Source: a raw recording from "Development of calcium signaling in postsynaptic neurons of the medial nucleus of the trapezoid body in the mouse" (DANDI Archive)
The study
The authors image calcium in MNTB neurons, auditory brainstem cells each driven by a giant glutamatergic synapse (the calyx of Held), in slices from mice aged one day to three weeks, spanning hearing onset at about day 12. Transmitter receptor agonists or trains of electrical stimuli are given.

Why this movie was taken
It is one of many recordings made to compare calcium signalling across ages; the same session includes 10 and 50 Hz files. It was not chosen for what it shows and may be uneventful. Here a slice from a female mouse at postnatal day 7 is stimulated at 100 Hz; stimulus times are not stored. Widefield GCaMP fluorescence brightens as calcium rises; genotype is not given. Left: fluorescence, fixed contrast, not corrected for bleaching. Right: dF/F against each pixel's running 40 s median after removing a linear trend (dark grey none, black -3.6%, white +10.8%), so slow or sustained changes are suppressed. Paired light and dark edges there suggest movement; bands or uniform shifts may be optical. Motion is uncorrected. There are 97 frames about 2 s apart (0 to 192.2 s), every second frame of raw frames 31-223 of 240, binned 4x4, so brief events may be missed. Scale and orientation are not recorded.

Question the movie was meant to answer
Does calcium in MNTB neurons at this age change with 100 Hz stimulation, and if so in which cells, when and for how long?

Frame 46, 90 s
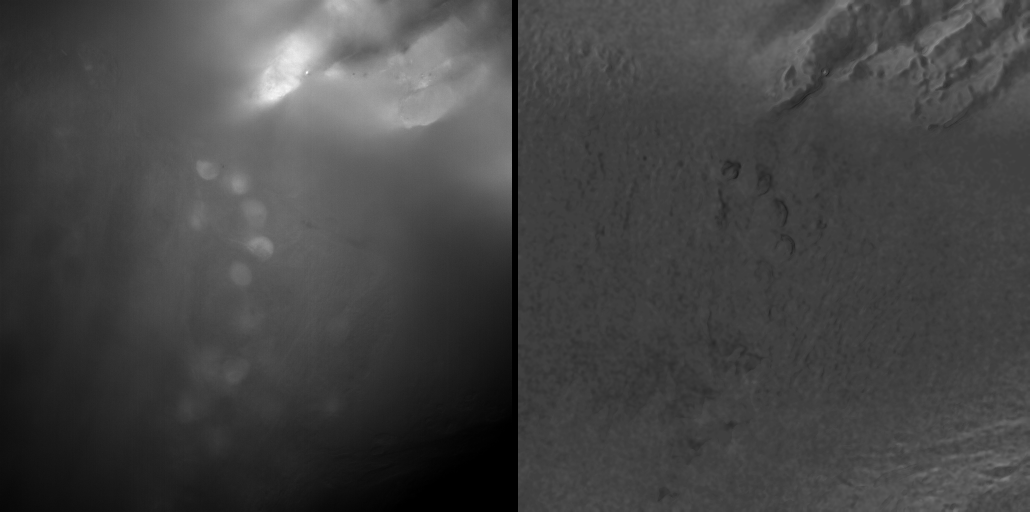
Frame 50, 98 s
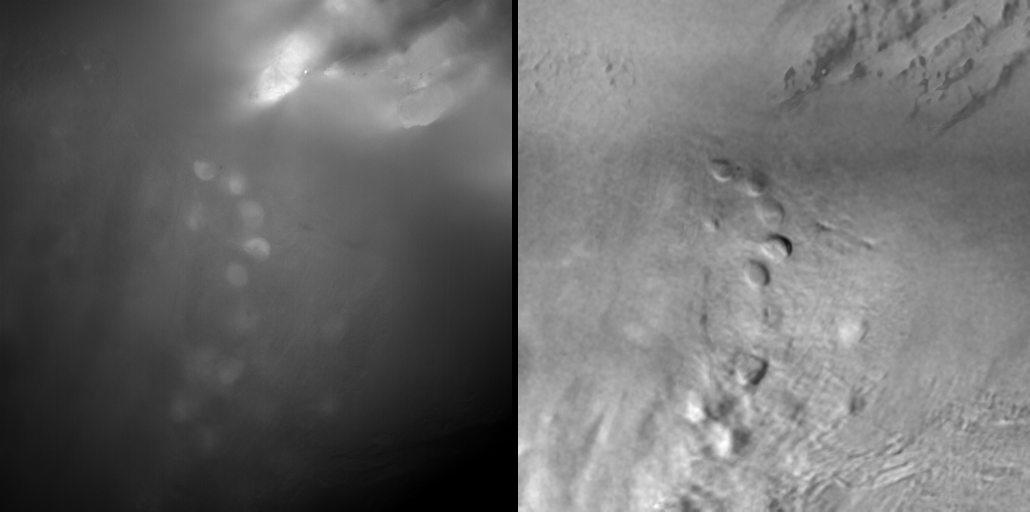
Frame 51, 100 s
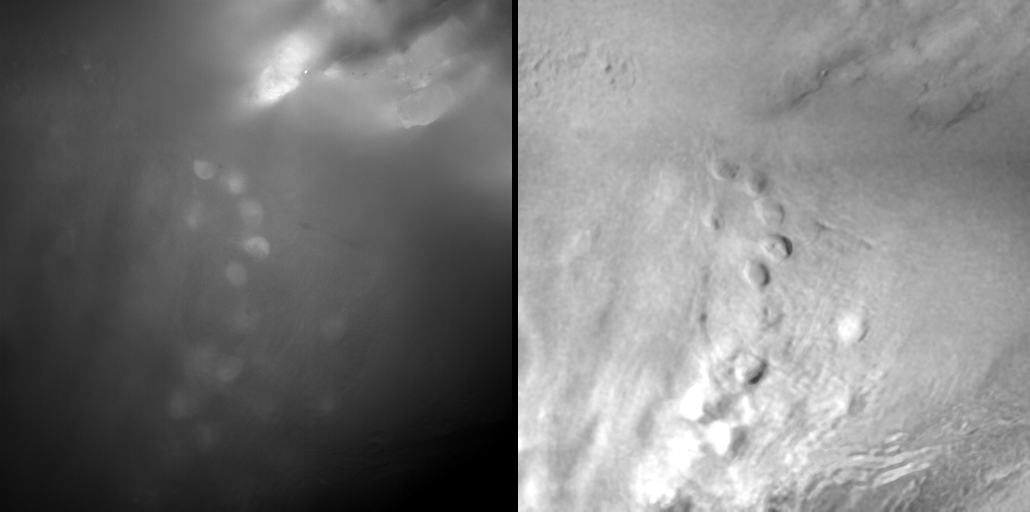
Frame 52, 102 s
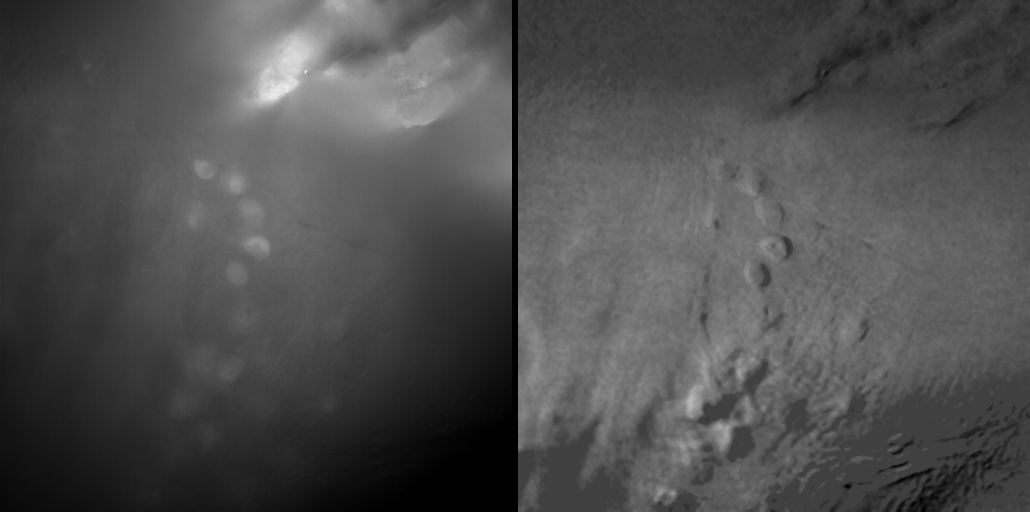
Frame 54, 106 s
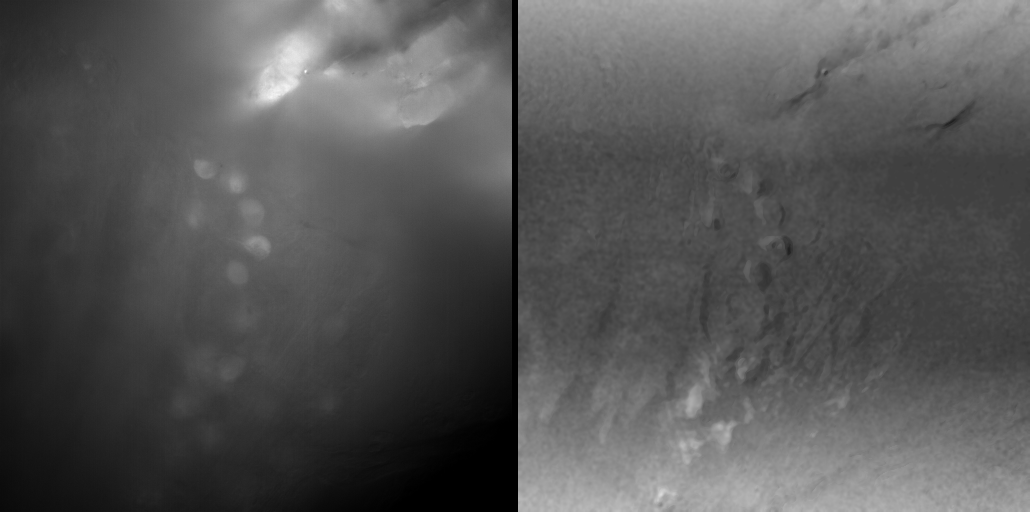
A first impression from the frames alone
One brief calcium event in the neuropil and a few neurons, with most focused somata not separable from the haze. Seen: between 96 and 102 s the neuropil rises and falls, and a round cell beside the chain fills across its whole body at 100 s, then merges with the neuropil by 102-106 s while still displaced. Later, comparable or larger movements (136-148 s, 160-166 s) produce paired rims but no filled round cell. Known: a 100 Hz train can load fibres, calyces and postsynaptic cells. Inference: this is the train response, with only some calyces recruited or only some cells loading enough calcium to see. The stimulus time is not stored and the tissue jump overlaps the rise.

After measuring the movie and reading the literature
Glow around silent cells mimics a calcium response
In one slice from a week-old mouse, a brief event that fits the nerve-stimulation train lit up a diffuse glow and at least two of thirteen measured spots in an auditory brainstem nucleus, while six sharply focused cells showed little or no light of their own, although measured without correction each would appear to respond by about 7%.

What cannot be tested comes first. The file stores no stimulus time, and no blocker, sham or same-session 10 or 50 Hz file was available. The cause is therefore inferred.

The event itself is seen. Diffuse fluorescence climbs over three sampled frames, then loses 3.7% in one step. Its first step comes with almost no movement, before the jump the first reader worried about. The time course fits the 5 s train in Methods. Four of five other movies rise at about the expected times, although this one starts 4-6 s later than the other three 100 Hz files.

Of 13 measured cells or spots, two clearly join in: the isolated round cell and one cluster cell, by 30% and 20% of their own fluorescence, against at most 4-5% in 160 quiet frame pairs. A third is probable at 7%; a fourth cannot be told from its noise. Focus and movement terms do not remove the first two.

Six focused cells behave differently. Between the peak and the next frame they change by -2.1 to +0.4% while the haze around them falls 2.9-4.5%. A 5% excess injected into the data is recovered in all six. The first reader called these cells not separable; they are separable, and hold no excess above roughly 6%. Against this, c4 and the side cell read 5-6% above the pre-event baseline, and small positive changes appear in some frame pairs. These may be residual displacement, since comparison with later, equally displaced frames removes them, but a weak and slow response remains possible. Light gain is a poor explanation: a later step in brightness changed focused-cell contrast by 3-9%, and the train event did not.

One part of the interpretation needs correcting. GCaMP6f is driven by GlyT2-Cre to avoid presynaptic signal, so calyces and excitatory fibres are unlikely sources of the haze. Blurred dendrites and deep somata are the simplest source, untested. Incomplete recruitment agrees with the paper's patch recordings, where about half the cells spiked reliably and the others mostly did not.

The practical point is about measurement. An ordinary region on each of the six focused cells reads 6.7-7.4% at the peak, and the tissue beside it 6.4-7.6%. Nearly all of that apparent response is shared. The paper averages in-focus regions, with no subtraction in the Methods I read. How far this affects its averages cannot be judged from one recording. A motionless P8 movie also shows discs brighter and duller than the haze, unchecked cell by cell. Contamination by out-of-focus light is well known; new here is only a worked case in this preparation.

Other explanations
1. Motion or focus (4% for the event). For: 3.5 px jump at f50. Against: haze rises before it; ten large-motion pairs outside the event give at most 2.3% in the isolated cell and 5.0% in the cluster cell, against 30% and 20%; adding a focus term leaves 31% and 18%. Movement may itself accompany the train: rec_16244235 and rec_16244208 also move at f47-49.

2. Illumination (2%). For: row flicker and the unexplained f73 step. Against: gain should change focused-cell contrast with the haze; it did at f73 and did not at f51-52. f48-49 alone does not separate the two: focused-cell changes were 0-3.7% with haze 1.9-2.3%.

3. Focused cells respond weakly or with slow decay, or are saturated (25%). For: c4 and side +5-6% over the pre-event baseline. Against: these coincide with the 3.5 px displacement, and against f57-59, when the tissue is still displaced, the six cells read -2.5 to +1.3%. A response lasting beyond 12 s would pass that test. Saturation untested.

4. Haze from glycinergic axons, autofluorescence or presynaptic leak rather than blurred MNTB cells (25%, haze only). Untested.

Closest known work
Nearest: PMC13679670 (opened; same dataset): same train response, and partial recruitment by patch recording. Left as new: within one P7 movie, which visible cells respond, and that focused-cell ROI dF/F is nearly all shared haze.

PMC5823956, FISSA (opened, passages): out-of-focus light contaminates ROIs, especially when the neuropil is driven by the protocol. Same principle; two-photon in vivo rather than widefield MNTB slice.

PMC13197447 (opened, keyword passages): non-calyceal inputs to MNTB soma and dendrites give a plateau depolarisation in trains. Possible cause of haze; gerbil electrophysiology, no hit for calcium imaging.

PMC6338468 (abstract only, not opened): GCaMP neuropil signal of interneurons alongside individual somata. Different tissue and method.

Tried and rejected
Gamma 1.2 decoding rejected (poor match to the dF/F panel); percentages from checks are not quoted. Soma-minus-annulus traces showed chain cells gaining about 1-2% of total F that outlasted the event with the displacement; replaced by a fit with motion terms. Displacement regression: isolated cell +53%, cluster cell +27%; c1, c2, c4, c5 negative by 4-8% at f50, so this model is imperfect. Automatic cell detection misaligned; spot brightness did not predict response in 3 of 4 movies and related negatively in the moving rec_16244235, so I make no claim that bright cells are silent in general. Hand-picked discs in rec_16244221 and rec_16244092 were chosen from the map and are illustrative. Could processing produce it? The right panel's running median and its flat grey patches distort shape and timing, so all tests used the left panel. It is 8-bit, compressed, binned and every second frame: this can hide brief or weak responses and blur onset by about 2 s, but cannot make two local cells rise while six do not. Widefield summing over depth does produce the shared haze, which is the point. The excerpt omits raw frames before 31 and after 223.

